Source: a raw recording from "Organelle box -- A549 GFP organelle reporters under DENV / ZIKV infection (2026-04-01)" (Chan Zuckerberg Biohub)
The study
Live human lung adenocarcinoma cells (A549), each well carrying one GFP-tagged organelle marker, were imaged in 3D on a spinning-disk confocal. Wells were uninfected or given Dengue or Zika virus, two wells per condition. With this marker there are 18 uninfected, 18 Dengue and 17 Zika fields.

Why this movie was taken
It is one field of many from a systematic collection, not chosen for what it shows; this one is from Dengue well A4. Left panel: GFP-SEC61B, an endoplasmic reticulum marker, as the archive's maximum projection, which may not span the cells' whole depth; gamma 0.7, fixed contrast, brightest parts can saturate. Right panel: the same field in label-free phase reconstructed from brightfield, one plane. Four frames, at 0, 6, 12 and 18 h after the first; 0.352 µm per pixel. Filming began a few hours after virus was added; the exact delay and dose are not given. No channel reports which cells are infected. Cells can move, divide or detach unseen between frames. Bleaching, drift and focus were not corrected.

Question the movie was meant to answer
In a well given Dengue virus, do the distribution and brightness of the endoplasmic reticulum marker and the state of the cells change over 18 h, and does any change differ from uninfected wells?

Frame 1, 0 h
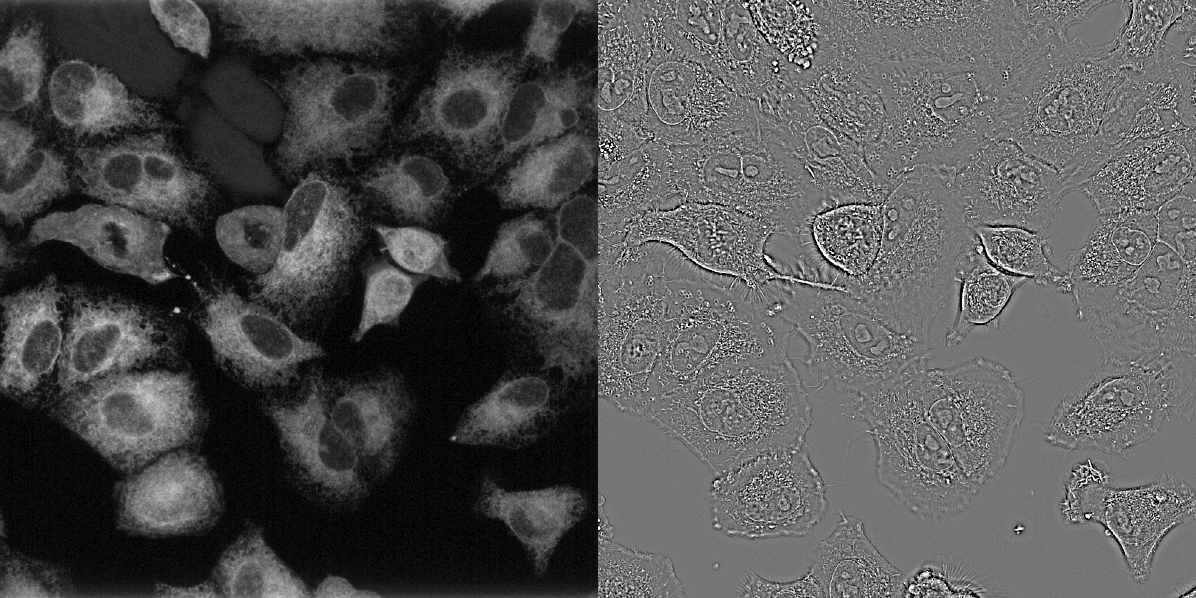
The endoplasmic reticulum (ER) of these A549 cells is a continuous membrane system: the nuclear envelope, dense perinuclear sheets and a peripheral tubule network. SEC61B belongs to the SEC61 translocon, through which ribosomes thread new secretory and membrane proteins, so GFP-SEC61B outlines this membrane. Dengue depends on it: from other work, its polyprotein is inserted at the ER, its RNA replicates in ER membrane invaginations, and new virions bud into the lumen. The experiment asks whether that takeover reshapes the network or harms the cells.

At this point most cells look healthy and in interphase. They are flat and spread, with nucleoli in phase, rimmed nuclei, and ER that is densest near the nucleus and thins to a lacy edge. Two cells without a clear nuclear rim, one of them rounded, have more uniform ER around an irregular central gap, probably mitotic chromosomes excluding membrane. Two small, bright, adjoining cells may be recent daughters, their ER concentrated by their compact shape. A few cells are very dim, so marker expression varies before any viral effect need be invoked.

No cell shows a distinctive ER rearrangement. Infection may be early, or absent from many cells; neither panel can identify infected ones.

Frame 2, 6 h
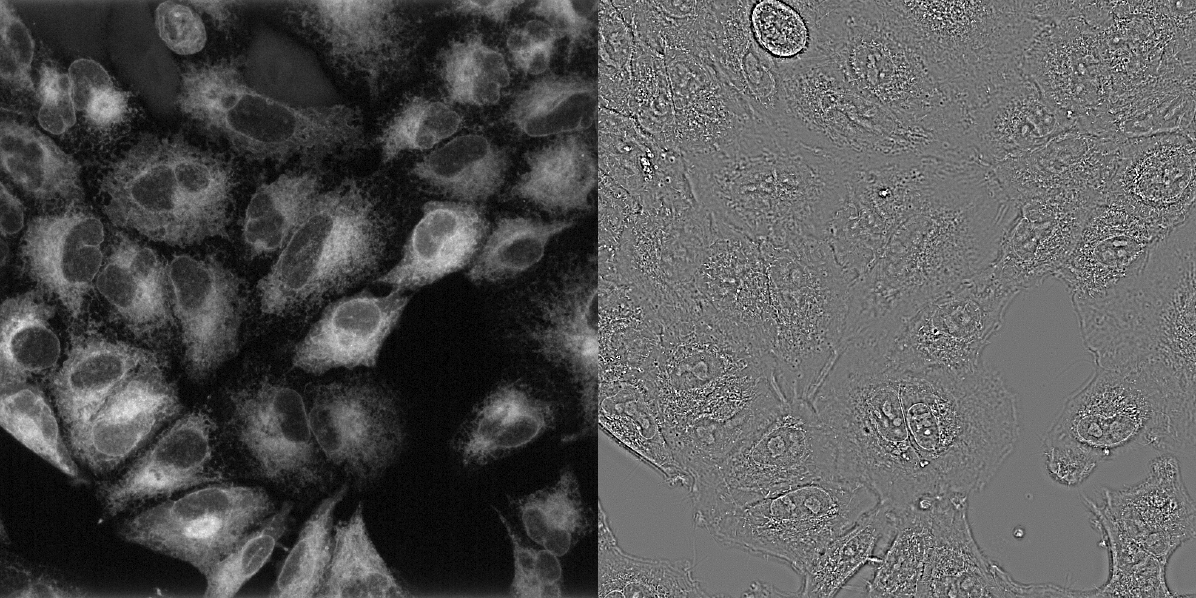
A few cells now pack ER into a compact mass beside the nucleus. Having most of the ER on one side of the nucleus is not itself new: several cells had it at 0 h, and uninfected wells show it too, because thick ER near the cell centre projects brightly. What stands out is the density. The clearest case, at the lower edge of the sheet, has a very bright GFP-SEC61B mass against its nucleus, and a cell near the upper left has a second; a few others show weaker patches. Four patches exceed 30 µm², where there was none at 0 h, but uninfected fields at this hour have none or one. In other work, flaviviruses including dengue concentrate ER in perinuclear replication compartments [PMC10754076], so this could be early takeover, though the numbers are small and most cells keep a normal lacy network.

Otherwise the population behaves healthily. Cells have migrated and spread into much of the left and lower open space. No cell near the two suspected mitoses still shows the central gap, which fits completed division, though the 6 h step hides it. The suspected daughters have probably separated and flattened, with rimmed nuclei. One cell near the top is rounded, either dividing or loosening; neither is established.

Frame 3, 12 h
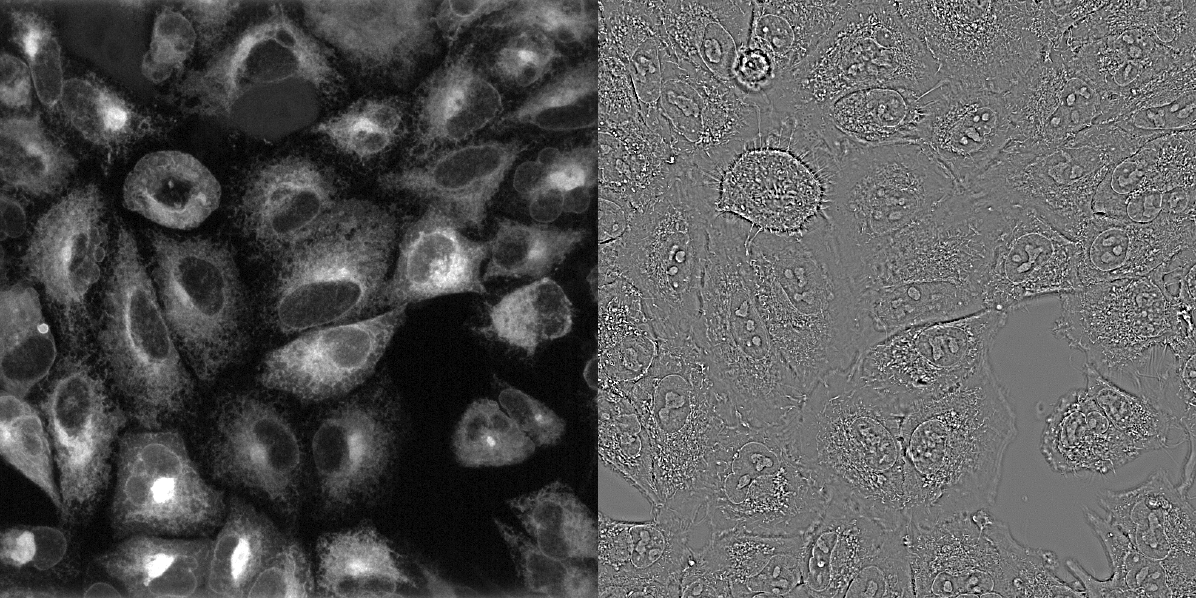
Many cells now concentrate ER membrane into compact masses beside the nucleus, strengthening the case for viral remodelling suggested at 6 h. Patches above 30 µm² have risen from four to fifteen, and three GFP-SEC61B masses along the lower edge saturate; others lie near the upper left and right. Milder cells show only a crescent along one nuclear side, perhaps an earlier stage. Several masses sit against indented or lobed nuclei, as if pressing on them, though lobing was present at the start and is common in uninfected cells. The surrounding network stays lacy, and typical ER brightness is unchanged, so ER is being locally gathered or added, not lost throughout the cell.

Uninfected wells with the same marker do not do this: at this hour four fields from two wells have at most four such patches, nearly all dim, and only one compact bright block, in a cell that seems to be in mitosis. A field from the other dengue well has even more masses than this one. The tag alone or time in culture is therefore an unlikely cause, and viral replication membrane is the likeliest, although no channel shows which cells are infected and virus-induced ER stress could contribute.

Most cells remain attached and spread. One large rounded cell, held by retraction fibres, has ER around a central gap and is probably in mitosis, so proliferation apparently continues.

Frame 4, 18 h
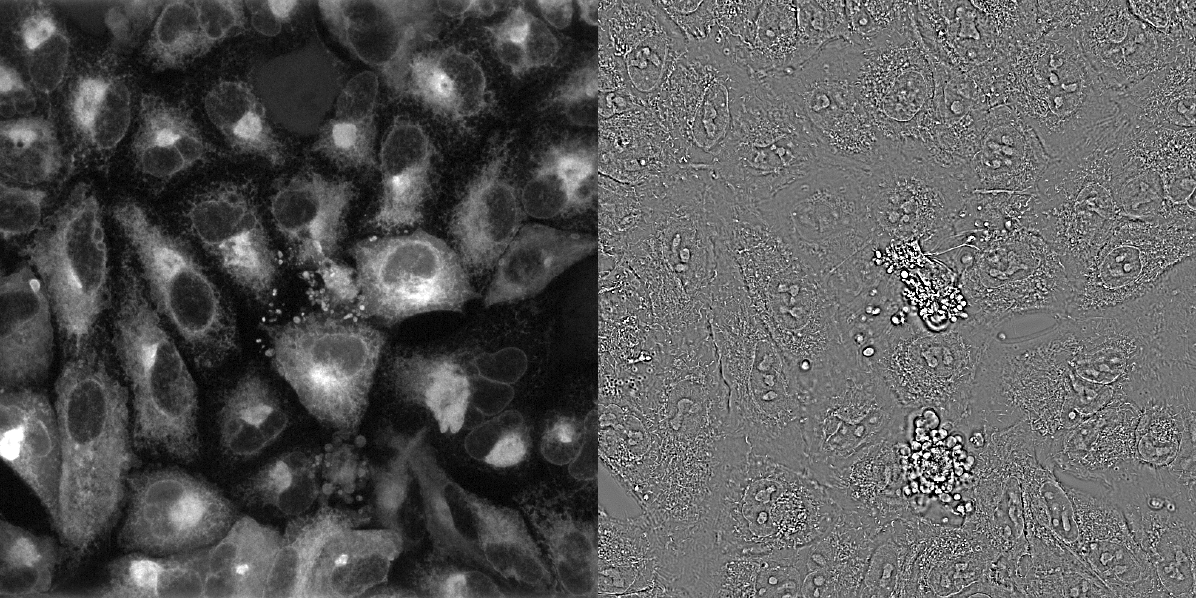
Gathering of ER membrane beside the nucleus has become the prevailing state: most cells now hold a GFP-SEC61B mass or dense patch there, including many where it was faint or absent at 12 h. The change is mainly one of spread. Patches above 30 µm² have gone from 15 to 23, mostly about 30 to 95 µm², but the brightest are no more numerous, and one formerly saturated mass near the lower edge, probably in the same lobed-nucleus cell, is now dimmer. Several masses fill a notch in the nucleus or the cleft between its lobes, so packed membrane is probably deforming the envelope, or settling into existing hollows; in other work the Zika ER compartment bends the nucleus into a bean shape [PMC8699624]. A lacy network persists around them.

Uninfected fields still have at most two such patches each at this hour despite crowding of their own, so crowding or marker-driven ER stacking explains this poorly. Advancing dengue replication is the best reading, but no channel shows virus, and ER stress caused by infection could contribute.

Two cells have died, breaking into clusters of phase-dense blebs, some containing GFP-SEC61B. This fragmentation suggests apoptosis, which dengue can trigger in other work, though uninfected wells also contain occasional dying cells. Which cells died cannot be traced across 6 h. Their neighbours remain spread, and cells now cover nearly all of the former gap. The rounded cell is gone; it may have divided, but its daughters cannot be identified.

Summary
The ER of A549 cells is one continuous membrane system: nuclear envelope, perinuclear sheets and peripheral tubules. GFP-SEC61B outlines it. In other work, dengue makes its proteins at this membrane, replicates its RNA in ER invaginations and buds into the lumen, and flaviviruses gather ER into large perinuclear compartments [PMC10754076].

At 0 h most cells had lacy ER, often heavier on one side of the nucleus but without a compact mass. By 6 h two cells held a dense mass beside the nucleus, and a few others had weaker patches. By 12 h masses or crescents had formed in many cells, and by 18 h in most. A peripheral network persisted, so the ER was reorganised locally rather than lost. Uninfected wells did not develop this change, so viral remodelling is the likeliest cause, though no channel shows virus.

The population stayed mostly healthy: cells migrated into open space, nearly all of which was covered by 18 h. Probable mitotic cells at 0 and 12 h suggest continuing proliferation. Two cells had fragmented by 18 h, resembling apoptosis.

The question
Yes for the ER marker. Dense patches larger than 30 µm² numbered 0, 4, 15 and 23 at 0, 6, 12 and 18 h. Four uninfected fields from two wells never had more than four, mostly faint, at any time, while a field from the second dengue well went from 0 to 23, with 26 at 12 h. The change is therefore one of distribution: typical ER brightness stayed level, the masses became brighter than any but rare spots in uninfected cells, and from 12 to 18 h more cells gained masses without the brightest becoming more numerous. Projection, gamma and saturation prevent a measure of total ER or protein. Cell state differs little: cells in both conditions spread, divide and fill gaps, and two deaths by 18 h are too few to attribute to virus, since uninfected fields also contain dying cells. Fields within a well are not independent, so this rests on two wells per condition, and infected cells cannot be identified one by one.

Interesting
1. ER masses often occupy nuclear notches or clefts between lobes (12 and 18 h). Packed membrane may indent the envelope, as reported for Zika, where the nucleus becomes bean-shaped [PMC8699624], or settle into hollows: lobed nuclei are common here at 0 h and in uninfected wells. The direction is unknown. Frequent 3D imaging with a lamin marker would show which comes first.

2. A few masses at 18 h surround a small hole lacking marker. In other work Zika, and similarly dengue, shapes the ER into a ring, and for Zika the centrosome organises it [PMC8699624]; a vacuole or lipid droplet could look alike. Reports conflict on whether microtubules matter: they organise the compartment in one study, but its growth and movement did not need them in another [PMC10754076]. Centrosome, Golgi and lipid stains, plus nocodazole, would test this here.

3. Cells change at different times, with several of the brightest 12 h masses near the lower edge. Staggered infection, local spread or uneven marker expression could explain this; evidence for clustering is weak. Strong ER stress also makes SEC61-labelled whorls, which extra SEC61B did not promote [PMC8026990], so stress remains an alternative. Staining viral RNA or NS3 afterwards, with untagged ER and a stress marker, would test whether masses follow virus.

